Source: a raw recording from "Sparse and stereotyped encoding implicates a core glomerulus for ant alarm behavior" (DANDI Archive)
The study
The authors image odour-evoked calcium signals in the antennal lobe, the brain's first smell centre, of living clonal raider ants (Ooceraea biroi). They ask how alarm pheromones are represented across its glomeruli and how alike this is between individuals. The collection covers alarm pheromones, general odorants and a paraffin oil control in many ants.

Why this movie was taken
It is one trial of the unilateral alarm pheromone series, not selected for its outcome. The worker (98-104 days into adulthood) expresses GCaMP6s in olfactory sensory neurons (ObirOrco-QF2, 15xQUAS-GCaMP6s); glomeruli brighten as calcium rises in the axons. The alarm pheromone 4-methyl-3-hexanol (0.75%) is given from 2.3 to 7.3 s. Two-photon imaging of the right antennal lobe; up is lateral, right anterior, though the picture may be rotated or mirrored. 40 volumes, about 1.2 s apart, 0 to 47.18 s; 0.385 µm per pixel. Each frame is a maximum projection of 8 of 33 planes, 15 µm apart (depths 35-140 µm), so depth is lost. Left: fluorescence, dim planes brightened. Right: largest dF/F among planes over the first two volumes, black 0% or less to white +150%; falls are not shown. Sideways shifts were corrected, but movement or depth drift can still cause speckle, patches or bright edges.

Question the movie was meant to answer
Does fluorescence change in the antennal lobe around the odour pulse and, if so, where, when and for how long?

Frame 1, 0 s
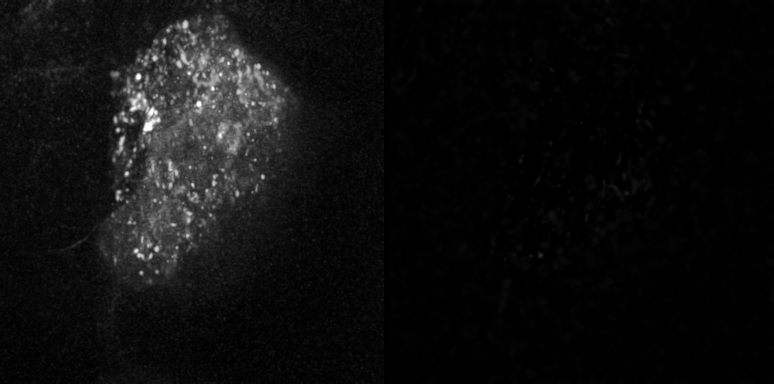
The antennal lobe is at rest here, before any odour arrives. It is the first relay for smell in the ant's brain. Olfactory sensory neurons in the antenna, each typically expressing one odorant receptor with the co-receptor Orco, send axons through the antennal nerve, and those sharing a receptor generally converge on the same glomerulus. Clonal raider ants have roughly 500 glomeruli (PMC11265976). When an odorant opens receptor-Orco channels, the neurons spike, calcium enters their terminals and GCaMP6s brightens, so the signal reports sensory input; local interneurons and projection neurons are not labelled.

The trial asks which glomeruli receive input when the ant smells 4-methyl-3-hexanol, and how long that input lasts. It is a close relative of the alarm compounds identified in this species' head, 4-methyl-3-heptanone and 4-methyl-3-heptanol, which unsettle workers and make them leave the nest pile (PMC9941220).

Resting GCaMP fluorescence fills the lobe's neuropil, with a diffuse haze and faint rounded patches, probably glomeruli overlapping in the projection. The many bright grains are probably axon swellings or accumulated indicator; brightness alone does not mean they are active. The dF/F map is almost empty, with only faint threads and specks consistent with noise or slight movement. Because this volume helps define the baseline, that emptiness is partly built in, but no glomerulus stands out as active.

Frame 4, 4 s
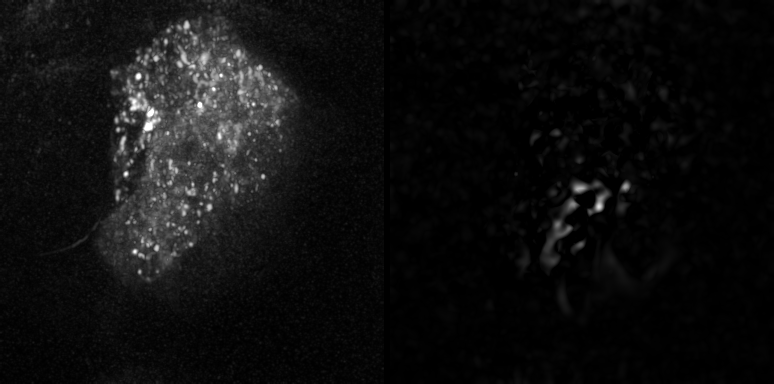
A local part of the antennal lobe probably shifts about 1.3 s after 4-methyl-3-hexanol begins, rather than starting to respond to it. dF/F stays near baseline through 2 s, then a curved, broken band brightens in the medial half of the lobe (if the stated orientation holds), while the lateral half shows only weak speckle. If this were calcium, the alarm pheromone would have opened a limited set of receptor-Orco channels, whose neurons end in a few neighbouring glomeruli.

Movement explains the band better. It is made of ridges around dark gaps rather than whole rounded glomeruli, faint V-shaped streaks light up beyond the lobe's edge in the same volume, and the resting grains in that region have rearranged. It is also early: in recordings made the same way, calcium responses were typically not detected during the first five volumes, to about 5 s here (PMC11265976). A true response should settle into stable glomerular shapes, start somewhat later and outlast the pulse.

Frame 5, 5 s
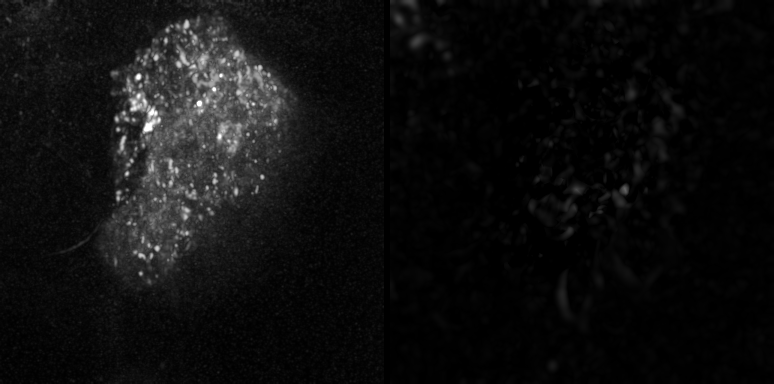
The antennal lobe shows no clear calcium response yet, although 4-methyl-3-hexanol is being delivered. The medial band has almost vanished within one volume, leaving a few faint fragments and a small spot near its former anterior end.

Sensory neurons can adapt, and the band could have been a brief onset burst. But GCaMP6s typically reports calcium falling over a second or more, and in other ants of this study responding glomeruli took many seconds to dim, so active terminals should have left a clearer, glomerulus-shaped remnant. Tissue movement explains the loss more simply: the fine fibre beside the lobe has shifted, grains in the medial half have rearranged again, and weak patches now appear outside the neuropil.

The faint signal along the anterior margin is no stronger than that background, so it cannot be assigned to glomeruli. Silence at 5 s does not rule out a response, because responding glomeruli in those other ants began to brighten only between about 5 and 8.5 s, presumably partly because odour takes time to reach the antenna.

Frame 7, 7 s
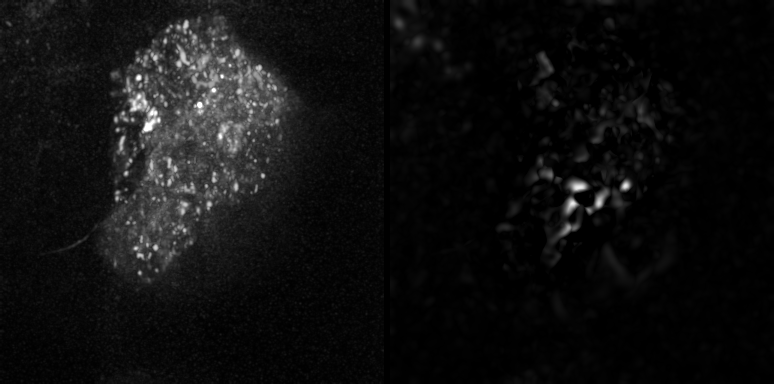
The antennal lobe moves again near the end of the pulse, but two small patches that do not follow the movement also begin to brighten, the first candidates for a response to 4-methyl-3-hexanol. At 6 s, with the medial band absent, a compact patch appears in the central posterior lobe, where dF/F had been near zero at 4 s. By 7 s it is still there, and a rod-shaped patch has appeared farther lateral along the posterior side. This onset, about 4 to 5 s after the valve opened, falls within the 5 to 8.5 s at which glomeruli brightened in other ants of this study. Calcium entering terminals of one or two receptor types could produce it.

The medial band flares at 7 s, close to where it appeared at 4 s. Steady sensory input should not switch on, off and on like this. The bright parts again rim dark gaps, the neighbouring fibre extends farther, and the V-shaped streak lies outside the neuropil, so displacement explains the band, perhaps from muscle or gut movement in the head. The two patches could also come from grains shifting in depth, so they need to hold their places and fade slowly to count as calcium.

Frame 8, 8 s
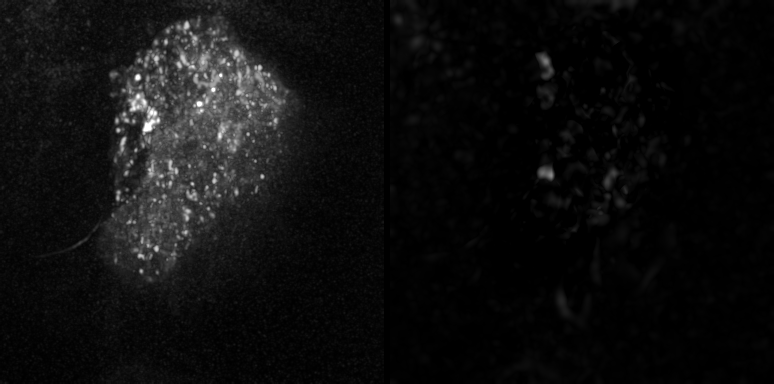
Two small posterior patches in the antennal lobe keep brightening about a second after the 4-methyl-3-hexanol pulse ended, while the moving medial band disappears. One lies in the central posterior lobe and began at 6 s; the other lies more lateral and began at 7 s. Both hold their places to within about a micrometre and have compact outlines. In other ants of this study, responding glomeruli were also still rising at this moment, so sensory axons in one or two glomeruli are probably receiving pheromone input. Bright grains lie nearby, so a small lasting depth shift could produce the same patches; slow decay in place would favour calcium.

No broad response accompanies them, which fits the sparse alarm pheromone coding described in this species (PMC11265976). The medial band has nearly vanished within one volume, and the compact spot at its anterior end has not kept its shape or place. Strongly active terminals should have left more of a decaying trace. The faint U-shaped streak outside the neuropil and the shifted neighbouring fibre show that tissue is still moving, so displacement remains the better explanation for the band.

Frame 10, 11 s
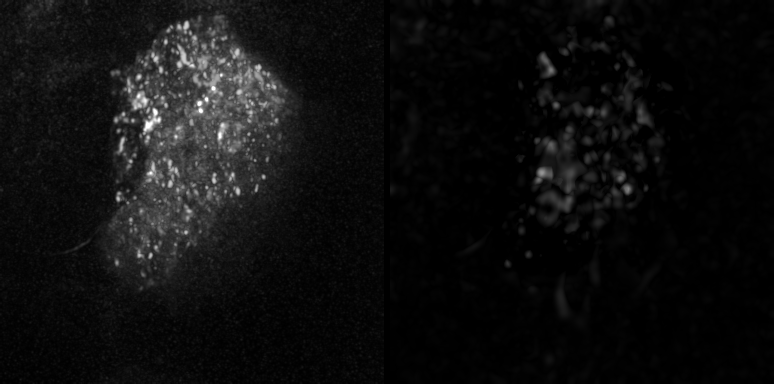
About 4 s after the 4-methyl-3-hexanol pulse ended, the antennal lobe shows two superimposed changes: a probable depth shift, and two posterior patches that behave like a small odour response. At 10 s dF/F rises weakly, then by 11 s many small patches cover much of the lobe. Most are grain-sized or rim dark gaps, the resting grains have regrouped and the neighbouring fibre has faded. Timing alone cannot exclude calcium, because responding glomeruli in other ants of this study peaked between about 8.5 and 13 s, but sudden speckle with regrouped grains fits displacement better.

The central posterior patch reaches its maximum at 10 s, roughly 55% above baseline, and is a little weaker by 11 s. The lateral posterior patch, a rod or wedge, stays near its first full brightness. Both have now held nearly fixed positions since 6 to 7 s while the rest of the pattern changed around them. A plateau of calcium in one or two glomeruli is the simplest reading, although a lasting offset of nearby grains is not excluded.

A smoother patch has also appeared beside the central one. It is more glomerulus-like than the speckle, but arising with the shift makes it doubtful.

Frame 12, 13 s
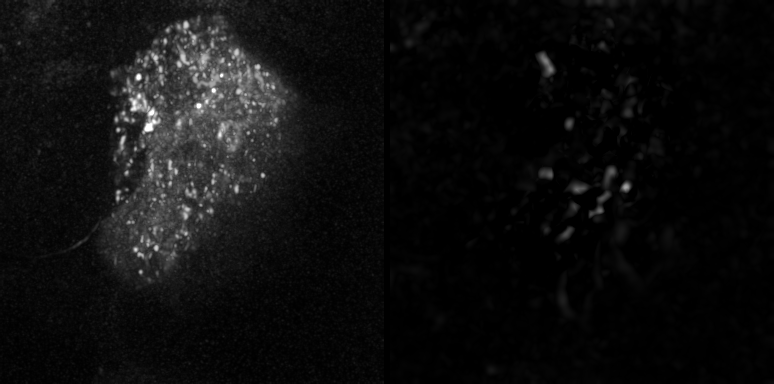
The antennal lobe is probably sliding between displaced positions, while the two posterior patches outlast both. By 12 s the widespread speckle has weakened, and by 13 s it is mostly gone. Parts of the medial band then return as broken ridges around dark gaps, nearly 6 s after 4-methyl-3-hexanol ended. The neighbouring fibre lengthens again, as it did with the 7 s flare, which strengthens the case that the band is displacement. The compact spot at the band's anterior end weakens and returns in place, probably a bright grain moving in and out of the sampled planes.

The smoother patch beside the central posterior one faded along with the speckle, which makes a glomerular response there unlikely.

The central posterior patch drops to about half its 10 s peak, as calcium clearing from sensory terminals would, although the displacement probably adds to the change. The lateral one is at its brightest, about 40% above baseline, and keeps its rod shape. It was absent when the lobe was in a similar position at 4 s, so this recurring displacement alone cannot explain it; odour-evoked calcium in a glomerulus there is the better guess.

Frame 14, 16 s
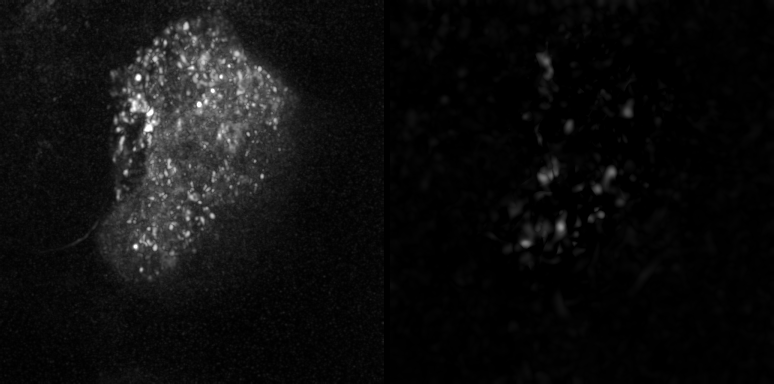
The antennal lobe is still moving after 4-methyl-3-hexanol, but the two posterior patches are slowly weakening beneath that movement. The medial band fragments by 15 s, and by 16 s its signal lies mostly in separate patches closer to the lobe's medial and posterior end, about 9 s after the pulse. Sensory terminals should not pass calcium from one glomerulus to another this way. The grains in that region have regrouped too, so displacement fits better, though spontaneous firing is possible.

The central posterior patch recovers slightly and looks striped at 16 s, but stays well below its 10 s peak. The lateral patch breaks from a bar into a more irregular trail and dims by about a third, still in the same place. Wobble on a slow decline is what a moving lobe would make of calcium clearing from terminals; responding glomeruli in other ants of this study also fluctuated while taking about 7 to 20 s to fall by half. Shifted grains remain an alternative for both.

A small oval spot between them and a bent remnant near the band's anterior end stay in place throughout. They began only after the pulse, so nothing yet separates them from a depth offset.

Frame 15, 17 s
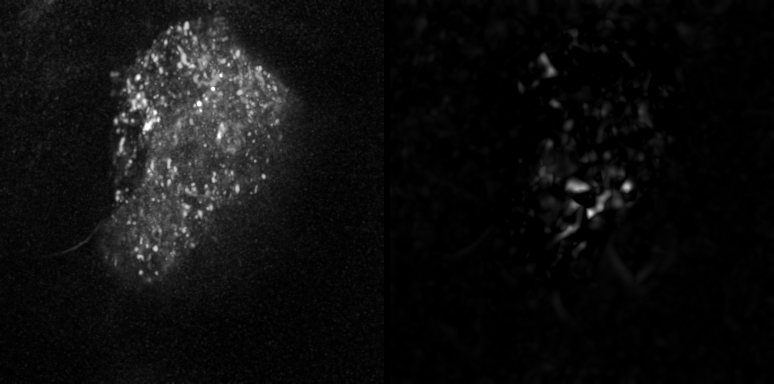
The antennal lobe has probably moved back into the displaced position seen at 4, 7 and 13 s, rather than firing a new response about 10 s after 4-methyl-3-hexanol ended. The medial band returns as strong bars beside sharp-edged gaps where dF/F is at or below baseline, as expected when bright grains slide away from their resting places. The V-shaped streak outside the neuropil reappears, and the neighbouring fibre shifts with it.

The patches near the medial and posterior end at 16 s have largely gone within one volume, faster than GCaMP6s in active terminals would usually decay. The bent remnant I called a candidate has lost its shape, giving way to a compact spot edged by a dark gap, so that reading is now weak.

Both posterior patches survive the jump. The lateral one regains its rod shape at about three quarters of its 13 s brightness, and the central one persists more faintly. Neither was there when the lobe was similarly displaced at 4 s, so a slowly fading odour response in one or two glomeruli still fits. The small oval spot between them keeps its place, slightly dimmer, but nothing ties it to the odour.

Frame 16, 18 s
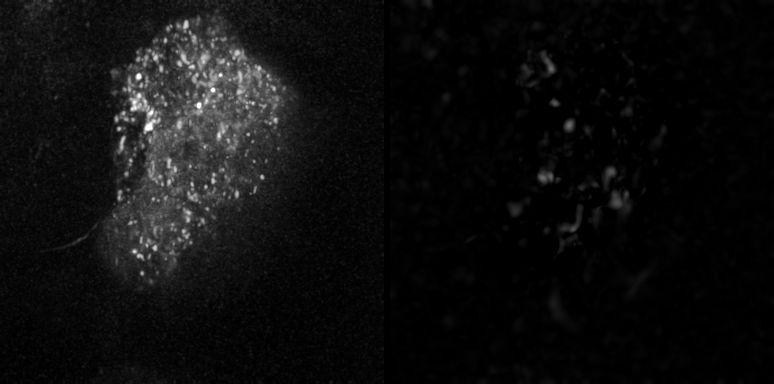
The antennal lobe has probably slipped out of its displaced position again, about 11 s after 4-methyl-3-hexanol ended. The medial band's strongest bars vanish within one volume, leaving thin, bent fragments. GCaMP6s in strongly active sensory terminals would normally leave a dimmer copy of the same shape, but here the pattern is replaced. The V-shaped streak outside the neuropil fades to one arm while the neighbouring fibre extends slightly, so the tissue has not simply returned to its starting position.

As the band collapses, the central posterior patch brightens slightly into a doublet, and the lateral one dims slightly. Both remain at the sites they have held since the end of the pulse, below their peaks. Small opposite changes like these are expected when movement modulates a slow calcium decline, so they do not argue against one.

The small oval spot between the posterior patches brightens in place, and a still smaller spot lateral to it holds from 17 s. Both are close to grain-sized, so a depth offset is likelier, though spontaneous local calcium remains possible.

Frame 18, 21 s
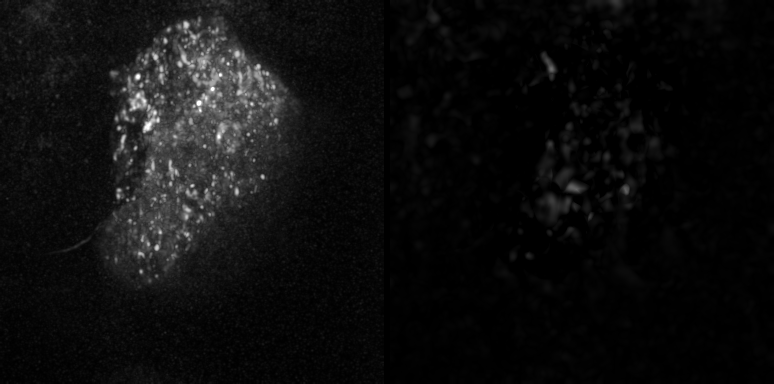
The antennal lobe is probably drifting into another displaced position, resembling the one at 11 s, about 13 s after 4-methyl-3-hexanol ended. By 19 s weak speckle spreads through the anterior half while the band's remnants dim. By 21 s the speckle reaches much of the medial and central neuropil, the V-shaped streak outside has almost gone and the neighbouring fibre has shortened.

The central posterior patch fades over these two volumes to about a fifth of its 10 s peak. With the decline seen since then, that suits calcium clearing from terminals, though the depth shift probably hastens it. The lateral posterior patch keeps its rod shape at about half its maximum. Meanwhile the small oval spot turns into a dome with a dark underside before disappearing, and its lateral neighbour is lost, as expected from a shift.

A smooth patch with a bright wedge beside it now lies medial to the central posterior site. Farther anterior, a rounded, glomerulus-like outline is clear in the resting fluorescence, but it was visible before the odour and dF/F there is only weak and patchy, so no strong sensory input is evident.

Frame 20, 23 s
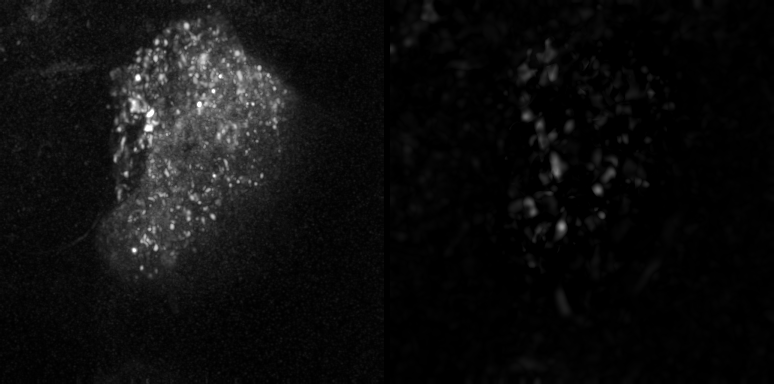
The antennal lobe has probably moved through one depth position into another, now nearly 16 s after 4-methyl-3-hexanol ended, rather than started a late response. By 22 s much of the central and medial speckle has gone, along with the smooth patch near the central posterior site. Such a patch could have been a glomerulus, but active terminals would usually have left a dimmer copy in place after one volume. The bright wedge beside it holds its place at 22 s, then is lost by 23 s.

At 23 s separate rounded and elongated spots appear together along the posterior side, from lateral to medial. Spontaneous firing could light several glomeruli, but at the same moment the neighbouring fibre fades, faint streaks appear outside the neuropil, and the resting grains regroup. The rounded outline farther anterior also blurs, as defocus would produce.

The central posterior patch that began during the pulse has fallen almost to baseline by 22 s, a time course like odour-evoked calcium. The lateral one is still a recognisable rod at 22 s, at about half its maximum, and is broken up among the new spots at 23 s.

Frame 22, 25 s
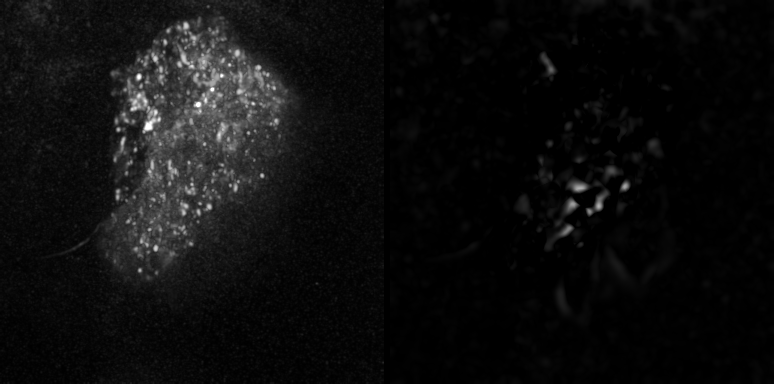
The antennal lobe has probably paused in one displaced position and then jumped back to the one seen at 4, 7, 13 and 17 s, nearly 18 s after 4-methyl-3-hexanol ended. At 24 s most of the posterior spots hold their places, and the medial one brightens into an arch, so they were more than single-volume flicker. A second steady volume would suit calcium held in a few glomeruli, but by 25 s nearly all are gone together, without the dimmer copies that GCaMP6s should leave in active sensory terminals.

The medial band replaces them as angular bars around dark gaps, while the neighbouring fibre extends sharply and the V-shaped streak returns outside the neuropil. That joint switch makes tissue movement the likelier cause of both patterns.

The lateral posterior patch is the exception. It regains the same bent-rod shape and place it had from 7 to 22 s, now at a little over half its maximum, whereas it was absent in this same displaced position at 4 s. Slowly clearing calcium in one glomerulus after the odour remains the best guess for it.

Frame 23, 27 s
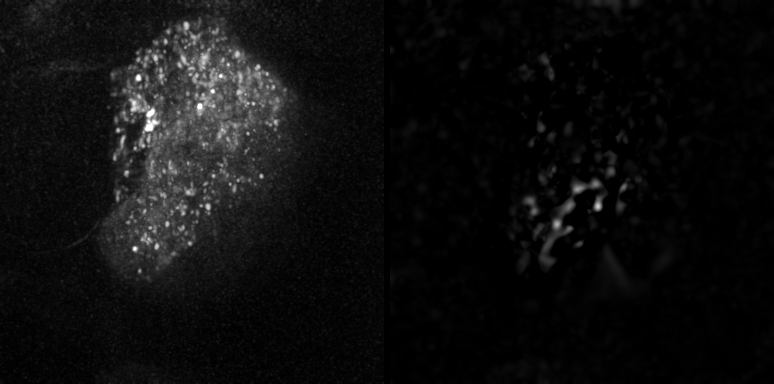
The antennal lobe has probably stayed near its displaced position instead of snapping out of it, now about 19 s after 4-methyl-3-hexanol ended. Unlike most earlier flares, the medial band survives into the next volume. Several bright parts keep their places, and the compact spot at its anterior end dims and lengthens, so its disappearance within one volume cannot be used against calcium this time.

Lasting calcium in sensory terminals should still preserve rounded glomeruli as they dim. Instead the separate bars join into a thin, branched ridge that reaches toward the posterior medial margin around dark gaps. A new bead appears beside a bar that shrinks, and a small curved doublet arises posteriorly near a lost wedge. The neighbouring fibre fades, another faint fibre appears beyond the lobe, and the outside V-shaped streak weakens but remains. This fits slow slippage within a similar position better than spontaneous firing, and nothing links it to the odour.

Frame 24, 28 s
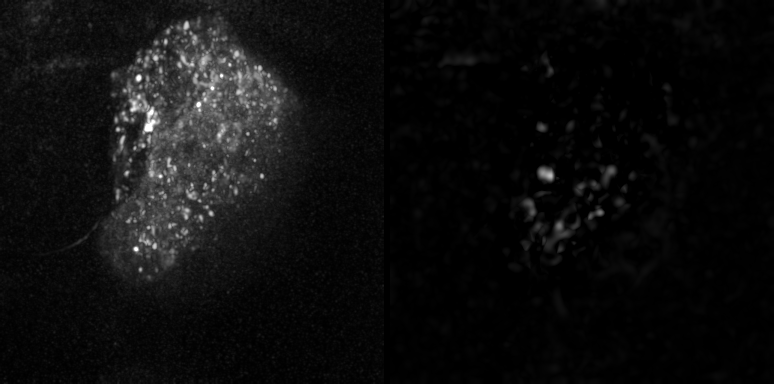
The antennal lobe has probably slid partly out of its displaced position, about 21 s after 4-methyl-3-hexanol ended. The medial band's anterior arch breaks into fragments within one volume, and the compact spot at its anterior end becomes a faint dumbbell. The V-shaped streak outside nearly disappears, the fibre beyond the lobe blurs, and a rounded glomerular outline like that at 21 s is clearer again. This suggests a return toward that depth.

The band's posterior branch and bead instead leave a dimmer copy in place, and the curved doublet beside them persists. That would suit calcium clearing from sensory terminals, but a partial slip would also spare some parts.

The brightest signal is now a smooth, rounded patch in the central posterior lobe. It is the patch that began at 6 s returning, at the same spot and with nearly the same shape, after fading by 22 s. Resting fluorescence there rises too, much as it did at 10 s. Renewed firing of the same sensory axons could do this without new odour. A grain carried back into the sampled planes could as well, and that possibility also makes the earlier episode at this site less certain. The lateral posterior patch has faded to about a quarter of its maximum.

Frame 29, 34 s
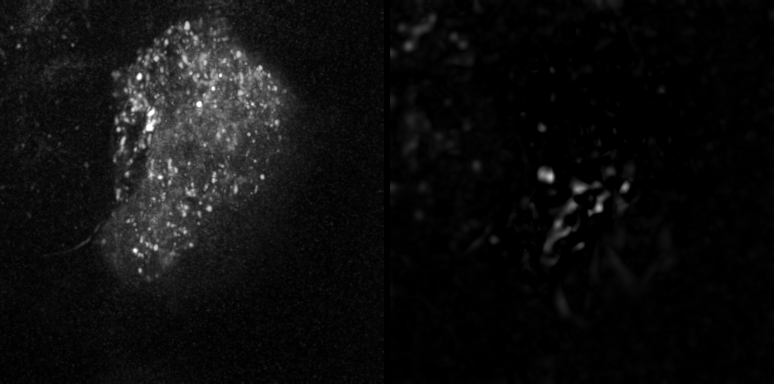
The antennal lobe has probably settled at a lasting new depth while still slipping back toward its displaced position, now nearly 27 s after 4-methyl-3-hexanol ended. From 30 s, small specks and faint patches appear in tissue beyond the lobe's posterior edge and stay, in both resting fluorescence and dF/F, as expected if another layer has entered the sampled planes. The medial band thins and breaks up by 30 s, then rebuilds by 34 s as bars around dark gaps, with the outside V-shaped streak returning; calcium need not explain this.

The lateral posterior patch is back near baseline from 29 s, apart from a brief faint trace at 30 s, and does not return even when the band does at 34 s. That completes one rise and slow fall lasting about 20 s after the pulse, the most response-like course in this trial so far.

The central posterior patch peaks at 29 s, loses about 40% by 33 s and partly recovers, staying in place throughout. Continued spontaneous firing into that glomerulus could hold it up, but so could a stably shifted grain at the same spot. This second episode starts too late to be driven directly by the pulse.

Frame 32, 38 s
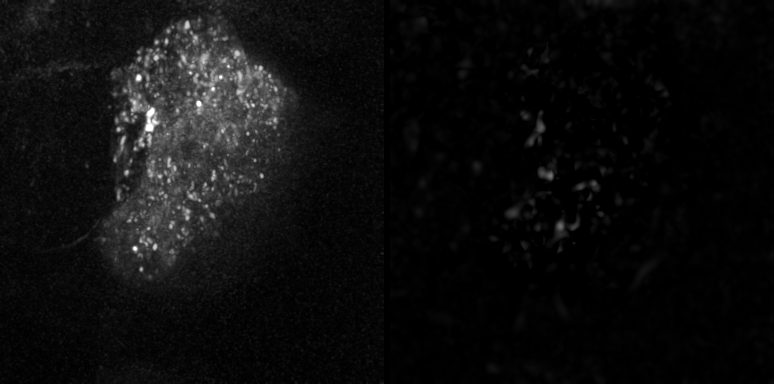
The antennal lobe has probably left its displaced position again and is drifting to a slightly different depth, about 30 s after 4-methyl-3-hexanol ended. The medial band collapses within one volume by 35 s, too fast for GCaMP6s in strongly active terminals, and by 36 s only thin ridges and a curved doublet have returned. The doublet persists at 38 s while the V-shaped streak outside fades.

The central posterior patch now dims in place, keeping its two-lobed outline but losing about half its signal from 35 to 38 s. Calcium clearing from one glomerulus could look like this, but responding glomeruli in other ants of this study mostly took far longer to halve. The specks beyond the lobe's posterior edge also fade and a blurred strand sharpens there, so the patch is probably partly leaving the sampled planes.

Lateral to it, a small spot grows into a branched patch over the brightest grain cluster, which has changed shape; a shifting edge explains this better than new sensory input.

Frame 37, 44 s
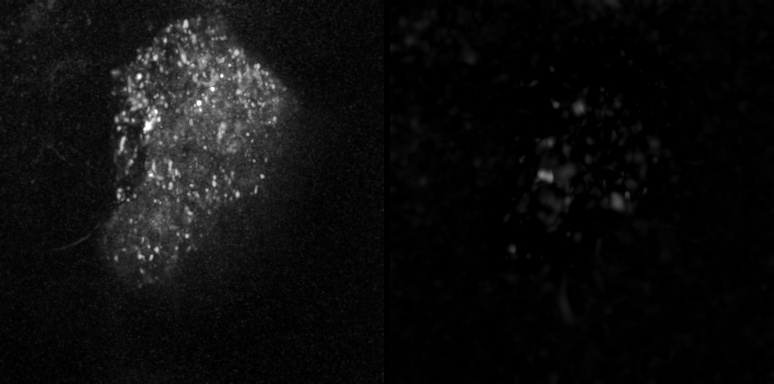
The antennal lobe has probably slipped briefly toward its displaced position, settled, then shifted to another depth, now about 36 s after 4-methyl-3-hexanol ended. At 39 s parts of the medial band and the outside V-shaped streak return together, while the branched patch over the brightest grain cluster disappears. By 40 s this exchange has reversed, too fast for GCaMP6s in strongly active terminals.

The central posterior patch doubles in one volume at 39 s, dips at 40 s and holds its two-lobed shape through 42 s, when most other signal has faded. The dimming by 38 s was therefore not lasting calcium clearance. Repeated spontaneous firing is possible, but a bright grain still lies there and the rebound came with the slip, so a lasting offset modulated by movement is likelier for this late episode.

At 44 s this patch dims as smoother, broader patches appear around it and farther anterior. They look more glomerulus-like than the speckle, but the grains lengthen and regroup and the fibre posterior to the lobe blurs away, favouring a depth shift over late sensory input.

